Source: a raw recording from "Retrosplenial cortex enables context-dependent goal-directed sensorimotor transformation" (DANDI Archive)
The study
Thirsty head-fixed mice learn to lick for water within 1 s of a 3 ms single-whisker deflection, but only while one of two background noises plays; licking after a 10 ms tone is always rewarded. The authors ask how context changes cortical activity between sensation and movement.

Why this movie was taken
It is one of many sessions combining imaging with a blue laser aimed at one cortical site per trial, to excite inhibitory neurons. Awake mouse PB188 (VGAT-ChR2, inferred) carries jRGECO1a (brighter with more neuronal population calcium). Widefield dF/F of left dorsal cortex through the skull; no single cells. Anterior right, lateral up, midline along the bottom; top right corner outside the brain. Brown noise throughout (whisker unrewarded). Four 5 s trials are joined, so the picture jumps at 5, 10 and 15 s. Each laser lasts 1 s: 1 s whisker, no lick, laser at control site off the left edge; 6 s tone, first lick ~6.3 s, water, same laser site; 11 s no stimulus, no lick, laser at x 49%, y 74%; 16 s whisker, no lick, laser at x 83%, y 31% (from left, top). Frames 0.1 s apart, each averaging 5; pixels 27.8 µm. Blood volume, movement and laser artefacts in jRGECO1a can alter brightness; no haemodynamic correction. Other movements are not listed.

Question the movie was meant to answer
Where and when does cortical brightness change around each stimulus, lick and laser period, and does it differ between trials?

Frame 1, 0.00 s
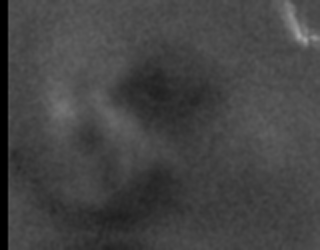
The dorsal cortex of one hemisphere is at work here in an awake mouse: visual and retrosplenial areas toward the back, somatosensory cortex with its whisker barrels more lateral and central, and motor and frontal areas toward the front. A whisker deflection normally travels through brainstem and thalamus to the barrel cortex, which excites secondary somatosensory and whisker motor cortex within tens of milliseconds; licking recruits frontal motor areas. In trained mice, context could determine whether that sensory volley goes on to drive a lick. jRGECO1a reports summed calcium from many neurons and their processes. The laser should excite ChR2-bearing GABAergic interneurons, which silence neighbouring pyramidal cells, so a brain target should lose calcium signal unless artefact masks it.

Now, one second before the first whisker stimulus, the cortex is in ongoing, uneven activity rather than at a flat rest. Signal is low over a central-lateral territory, probably somatosensory cortex, and along a posteromedial strip, probably retrosplenial. It is modestly higher in a posterior patch and an oblique band between these low zones, probably visual and parietal cortex. Spontaneous state or uncorrected blood volume could each produce this pattern, and a single frame cannot separate them. Brown noise means the coming deflection earns nothing.

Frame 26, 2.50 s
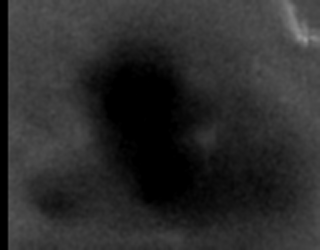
Somatosensory cortex responds around the unrewarded deflection, then swings into a deep, widespread loss of signal. Activity waxes and wanes beforehand: visual and more anterior patches brighten by 0.4 s, and a focus lights up at 0.8 s at the front of the probable barrel field. In the first 0.1 s after the whisker moves, activity extends back into the probable whisker barrels, which gain about 1.5% and stand out sharply from their surroundings. Thalamic input probably drives this step, on top of activity already under way. It fades by 1.3 s, while tongue and jaw somatosensory cortex strengthens at 1.5 and 1.9 s.

Posterior cortex, probably visual, darkens as the laser starts at 1.0 s, stays mostly low until 2.1 s and recovers by 2.2 s. It lies nearest the off-field control site, so stray light exciting its interneurons probably contributes, although it had also dipped briefly at 0.7 s.

By 2.5 s a different loss fills barrel, medial and frontal cortex. The laser has been off for half a second and this low is not centred near it, so withdrawal of network excitation, perhaps with movement, is likelier than direct silencing.

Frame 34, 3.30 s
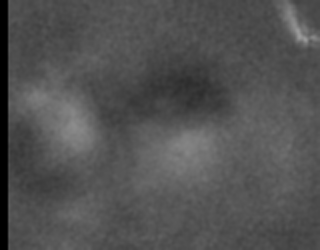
Cortex comes out of its widespread low-calcium phase abruptly, then returns to patchy activity. The loss still covers somatosensory and medial frontal cortex at 2.6 s, but most has gone by 2.8 s, lasting longest in lateral somatosensory cortex, probably between the whisker barrels and the tongue and jaw area. Blood volume usually takes about a second or more to reverse, so a brief network-wide pause, ending as recurrent and thalamic excitation returns, fits better, although movement could still contribute.

Activity then returns unevenly. A posterior patch, probably visual or parietal cortex, strengthens from 2.9 s. By 3.2 s a second focus appears just medial to the remaining low zone, possibly limb somatosensory or adjoining motor cortex, and it broadens by 3.3 s. Lateral somatosensory cortex remains low, with its minimum now farther forward, probably in tongue and jaw cortex. More than 2 s after the deflection, and with no lick, these foci probably reflect spontaneous activity or unlisted body movement rather than whisker-evoked spread.

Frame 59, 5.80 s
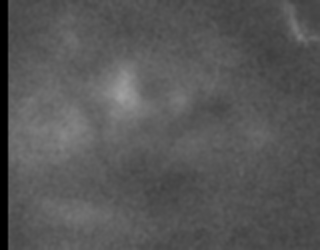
Dorsal cortex keeps cycling through active and quiet states without any listed event driving it. Late in the first trial, visual cortex and part of somatosensory cortex, probably including barrel cortex, gain calcium together by 3.7 s. The central activity concentrates farther forward by 4.1 s and peaks in probable tongue and jaw somatosensory cortex at 4.4 s, the strongest focus of this trial although no lick is listed. By 4.6 s it has collapsed and the strongest focus is posterolateral, probably auditory cortex. Such shifts within about half a second suggest changing network excitation, perhaps with jaw, whisker or body movement.

At 5.0 s a separate trial begins, so the sudden darkening is not a response. This trial opens with lows in posterior and anterolateral cortex around a spared central focus. They have largely filled in by 5.8 s, when a compact focus appears in probable barrel cortex. Tone and laser are still 0.2 s away, so this is spontaneous or movement-related. Lows before any stimulus also show that the network can lose signal regionally without a whisker deflection or laser.

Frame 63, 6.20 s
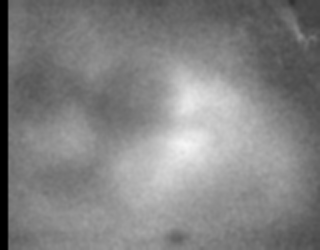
Frontal and anterior somatosensory cortex is being recruited strongly around the rewarded tone, before the first lick at about 6.3 s. The focus in probable barrel cortex fades by 6.0 s, while a separate one farther forward, in probable tongue and jaw somatosensory cortex, emerges at 5.9 s and intensifies at 6.0 s. Because it begins before the tone, spontaneous activity or an unlisted jaw or tongue movement probably contributes. A posterolateral patch, probably auditory cortex, rises at 6.0 s, peaks at 6.1 s and fades by 6.2 s, which fits a brief tone response.

Medial cortex, low at 6.0 s, then gains calcium within 0.2 s: a second focus, possibly limb sensorimotor cortex, joins a broad rise through tongue and jaw motor and anterolateral motor cortex by 6.2 s. The tone could be engaging licking circuits, with body or jaw movement adding sensory feedback. Barrel territory stays relatively low, and the rise is strongest far from the laser, so uniform laser light cannot explain the pattern.

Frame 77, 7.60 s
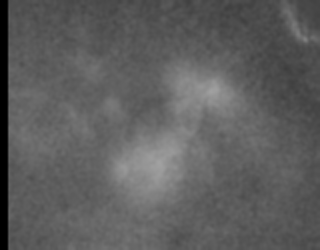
Sensorimotor and frontal cortex reaches its strongest activation just after the first lick, then stays engaged for most of a second. By 6.4 s both foci, probably tongue and jaw somatosensory cortex laterally and limb sensorimotor cortex medially, exceed the display range within a broad frontal rise. The first trial, without a lick, showed no comparable frontal surge. Motor commands, tongue and jaw feedback and water could all sustain it, though continued licking is not listed.

Posterior cortex, probably visual, instead falls abruptly at 6.6 s, stays mostly low to 7.0 s and recovers by 7.3 s, just after the laser ends. The same control laser accompanied a posterior low in the first trial, without a lick, and that one also lifted at laser offset. Stray blue light silencing the nearest cortex is therefore a probable cause. Here the loss starts about half a second late, perhaps because the tone and lick were driving visual cortex too.

Frontal and tongue and jaw signal falls mainly between 7.2 and 7.6 s, while the medial activity shifts backward, perhaps with trunk or limb movement. By 7.6 s only faint sensorimotor foci remain.

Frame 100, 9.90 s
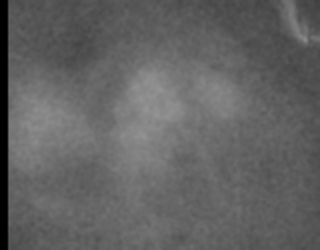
Sensorimotor cortex stays engaged for seconds after the rewarded lick, with its areas rising and falling separately. The lateral focus, probably tongue and jaw cortex, persists through 8.4 s, while the medial focus, possibly limb or trunk cortex, weakens to a faint patch and returns by 8.8 s. Continued licking or swallowing could sustain the lateral focus, and separate limb or trunk movements the medial one. The edge of the brain changes contrast between 7.6 and 8.8 s, suggesting that the animal moved, so some brightness change may be motion.

The front of the probable barrel field is active by 8.5 s and forms a distinct focus at 8.8 s. By 9.1 s it forms an arc with the lateral focus. Whisker barrels behind it, low around the tone, join between 9.1 and 9.5 s, and by 9.9 s a broad band links them to the weakening medial territory. With no deflection listed, self-generated whisking is a plausible source. Posterior cortex, probably visual, brightens by 8.0 s, dims around 9.1 s and strengthens again by 9.9 s, so it is fluctuating rather than showing lasting suppression after the laser.

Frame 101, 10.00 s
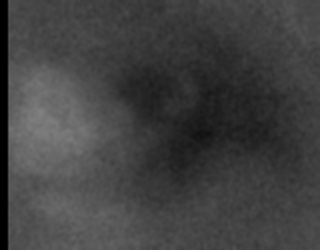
A third trial begins here, so the sudden loss of sensorimotor signal since 9.9 s is a join between recordings, not a fall in activity within 0.1 s. The cortex opens this trial with its front and back in opposite states. Somatosensory cortex from the front of the probable barrel field to the tongue and jaw area, and a band through limb sensorimotor toward frontal cortex, are low in calcium, with a slightly less reduced island between them. Whisker barrels farther back are intermediate, and posterior cortex, probably visual, is raised.

The second trial opened differently, with posterior cortex low and a central focus spared, so the starting network state varies between trials. The animal may be still, leaving sensorimotor areas with little movement-related drive, but blood volume or the dF/F baseline could also contribute.

No laser is on yet. The site it will hit at 11 s, in medial cortex, lies at the edge of this low, so a dim target later would not by itself show silencing.

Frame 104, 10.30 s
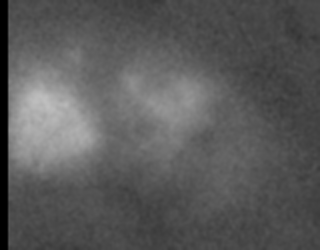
Somatosensory cortex leaves its quiet state within 0.3 s and becomes active alongside visual cortex, with no stimulus or laser yet. The slightly less reduced island seen at 10.0 s rises first, by 10.1 s. A small posterolateral focus, probably posterior barrel cortex, joins by 10.2 s, and by 10.3 s the two merge into a broad active patch. Recurrent excitation, perhaps boosted by thalamic input from whisking or another body movement, could recruit these neighbouring areas in turn.

Probable visual cortex strengthens into a compact, sharply bounded patch, while the posteromedial strip, probably retrosplenial, loses its slight elevation. This regional selectivity and speed fit changing neuronal drive better than slow blood volume or a uniform brightness shift. Arousal or unlisted visual input could contribute.

Medial frontal cortex rises only weakly, and the coming laser target stays comparatively low. Its surroundings are already changing, so silencing will have to be judged against a moving baseline.

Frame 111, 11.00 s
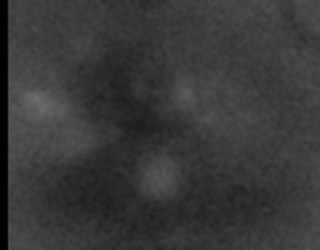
Cortex loses calcium signal almost everywhere as the laser begins, and in sensorimotor cortex the fall is abrupt. Only probable visual cortex was clearly declining beforehand: it holds its plateau to 10.6 s, then weakens by 10.8 s. Meanwhile activity shifts forward into a lateral focus, probably tongue and jaw somatosensory cortex, and by 10.8 s a second focus, probably limb sensorimotor, appears just lateral to the target.

Between 10.9 and 11.0 s both foci collapse, each losing about 3%, and barrel, whisker motor and posteromedial cortex drop with them. Excited interneurons silencing pyramidal cells, and so removing recurrent drive, is the likelier cause, because the drop coincides with laser onset and involves areas that had been nearly steady. In other cortex, photoinhibition spreads well beyond the lit spot for this reason [PMC6892606]. A spontaneous downswing may add to the visual decline.

The target itself stands out as a round, relatively bright spot. Blue light switches jRGECO1a to a brighter state without calcium [PMC4846379], so this is a light artefact. The spot therefore cannot show whether local pyramidal cells are silenced.

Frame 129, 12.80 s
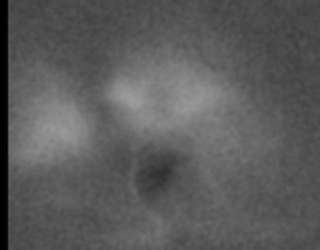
Cortex around the laser target stays deeply low in calcium during illumination, then rebounds into patchy activity. The low covers posteromedial and barrel territory at 11.3 s, is deepest in probable barrel cortex at 11.6 s while visual cortex partly recovers, and extends backward again by 11.9 s. Frontal cortex dips at 11.1 s and then largely recovers. Excited interneurons are probably removing local recurrent drive and output to connected somatosensory areas, here reaching barrel cortex about 2 mm away. The shifting, lopsided shape argues against a uniform light offset, though spontaneous fluctuation still contributes.

The target stays intensely bright until at least 11.9 s, but by 12.2 s both spot and low are gone, so both follow the laser. By 12.5 s visual and anterior somatosensory cortex gain calcium, and by 12.8 s barrel cortex joins, perhaps through post-inhibitory rebound, which is known after such silencing [PMC6892606], or through whisking or ongoing activity.

Meanwhile the target itself dims relative to its surroundings from 12.3 s, most clearly at 12.8 s. Lingering local suppression or recovery of light-switched jRGECO1a could do this. Blue light alone can also dilate arterioles [PMC5290324], but laser targets in a calcium-insensitive tdTomato mouse show no such dimming.

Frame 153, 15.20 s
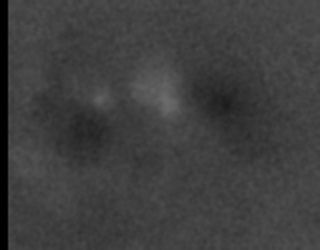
Cortex recovers at the former laser target and returns to shifting regional activity, with little sign of lasting suppression. The target's dimming is slight by 13.3 s and gone by 13.8 s, with only a faint trace again around 14.2 s. Returning network excitation has probably overtaken any residual inhibition.

Barrel, anterior somatosensory and frontal cortex weaken after 13.2 s and dip sharply at 13.6 s, but tongue and jaw somatosensory cortex is active again 0.1 s later, so this is a brief dropout rather than a sustained low. Probable visual cortex stays active through the dip and fades from 13.7 s. At 14.1 s a band in probable limb sensorimotor cortex lights up strongly; by 14.4 s, weaker, it borders a dark tongue and jaw territory. By 14.8 s activity lies farther forward as posteromedial cortex dims. Brain-edge contrast appears at 14.0 to 14.4 s, so limb or body movement may contribute.

A fourth trial begins at 15.0 s. By 15.2 s somatosensory cortex at the front of the probable barrel field is mildly active between posterior and anterolateral lows, the latter in tongue and jaw cortex behind and medial to the coming laser target, before whisker or laser.

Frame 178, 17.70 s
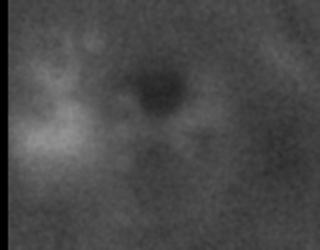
Barrel cortex answers the unrewarded deflection, and cortex nearest the frontal laser then goes quiet. Anterior somatosensory cortex is already brightening at 15.6 s and forms an arc by 15.9 s. At 16.0 s, as the whisker moves, activity shifts back into probable whisker barrels, which gain almost 2% in 0.1 s while the anterior focus fades. At 16.1 s secondary somatosensory and whisker motor cortex rise too, within a broad posterior and medial surge. The place and timing fit a whisker-evoked volley from thalamus, with arousal or a body movement perhaps adding the wider part. Probable visual cortex, deeply low at 16.0 s, recovers at 16.1 s and stays active to 17.7 s.

Frontal cortex does not join the surge. Tongue and jaw somatosensory cortex and frontal motor cortex, just behind and medial to the laser spot, sink together from 16.5 s to 17.0 s and recover by 17.4 s, whereas whisker barrels stay raised. This pattern follows the laser with some delay, so loss of drive from silenced frontal cortex is probable, though a spontaneous downswing could contribute. A compact low remains at the front of the barrel field at 17.7 s.

The bright target spot is nearly gone by 17.3 s, as expected of an artefact, and no clear dimming follows, unlike the medial site.

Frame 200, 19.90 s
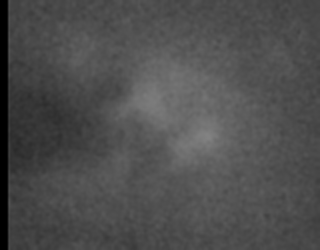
Somatosensory and visual cortex keep making large, separate swings after the laser has ended at 17.0 s, so the network produces them without laser or stimulus. Somatosensory cortex at the front of the probable barrel field turns from its low at 17.7 s into a strong focus reaching tongue and jaw cortex by 18.1 s, beside a deep low in probable limb sensorimotor cortex, while the whisker barrels farther back are not raised. By 18.4 s the low has taken over all three. Synchronous excitation followed by inhibition could explain this, perhaps with orofacial movement; contrast at the brain edge again suggests movement.

By 18.8 s signal is raised across most of the cortex, possibly through arousal. Visual and retrosplenial cortex then fall sharply by 19.1 to 19.2 s, rebound at 19.3 s, fall again and rebound at 19.6 s. These swings, about 0.3 s apart, are far too quick for blood volume. They resemble slow rhythmic bouts shared by visual and retrosplenial cortex in other awake mice, which run near 5 Hz [PMC12894671], although the steepest falls outpace jRGECO1a's usual decay, so movement may add to them.

By 19.9 s posterior cortex is mildly low and only modest somatosensory and limb sensorimotor foci remain. Without a lick, no frontal surge like the one at 6.4 s appears.

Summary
Dorsal cortex is a recurrent network that also receives thalamic input. jRGECO1a shows its regions constantly rising and falling, often within 0.1–0.5 s and without any listed event. Both unrewarded deflections were followed within 0.1 s by a focal rise in probable whisker barrel cortex (1.0 and 16.0 s), on top of activity farther forward. In the first trial, posterior cortex was low during the control-site laser (1.0–2.1 s), and a separate wide low followed at 2.4–2.7 s, after the laser. In the second, probable auditory cortex rose briefly at the tone (6.0–6.1 s). Frontal and tongue and jaw cortex surged by 6.2–6.4 s around the first lick, posterior cortex was low again late in the laser (6.6–7.0 s), and sensorimotor activity continued to 9.9 s. In the third, sensorimotor cortex dropped abruptly as the medial laser began and recovered by 12.2 s, except at the briefly dimmed target. In the fourth, tongue and jaw and frontal cortex near the laser sank at 16.5–17.0 s and recovered by 17.4 s. Large swings continued afterward.

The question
The movie answers it partly. Trials clearly differ: only the rewarded lick trial has a strong frontal-sensorimotor surge (6.2–6.9 s). It starts before the first lick at about 6.3 s, so tone, preparation and movement overlap. A probable whisker response can be placed in barrel cortex at both deflections, clearest at 16.0–16.1 s with secondary somatosensory and whisker motor cortex, but its size cannot be separated from ongoing activity. Laser-linked losses are probable around the medial site (11.0–12.0 s), beside the frontal site (16.5–17.0 s) and in posterior cortex next to the control site. Visual cortex was already declining before the medial laser, similar lows occur without light (2.5, 18.4 s), and artefact hides both targets. Single trials, different events and one noise context prevent averaging or any test of context.

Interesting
1. The control site may not be neutral. Posterior cortex was low during both control-laser trials and recovered within about 0.3 s of offset, with or without a lick. The same happens in another session of this mouse and in another jRGECO1a mouse, but a calcium-insensitive tdTomato mouse shows only slight changes without that recovery. I am fairly sure of the pattern; stray light exciting visual interneurons is the likely cause. A ChR2-negative jRGECO1a mouse and a light shield would test it.

2. The medial target dimmed after illumination (12.3–13.2 s), whereas the frontal target did not. The dimming is clear in this one trial, but a second target in the same mouse showed none, so its cause is uncertain. Residual inhibition or jRGECO1a recovery could produce it; vasodilation is less likely, since tdTomato targets do not dim. Repeated trials with electrical recording would separate them.

3. Visual and somatosensory cortex sometimes moved in opposite directions (2.4, 10.0, 18.4 s) but rose together at 3.7 and 12.8 s, and visual and retrosplenial cortex swung about every 0.3 s at 19.1–19.6 s. They may switch between coupled, opposed and rhythmic modes with arousal or whisking. I am fairly sure of the pattern, unsure of the cause. Pupil and whisker video with faster imaging and haemodynamic correction would test it.

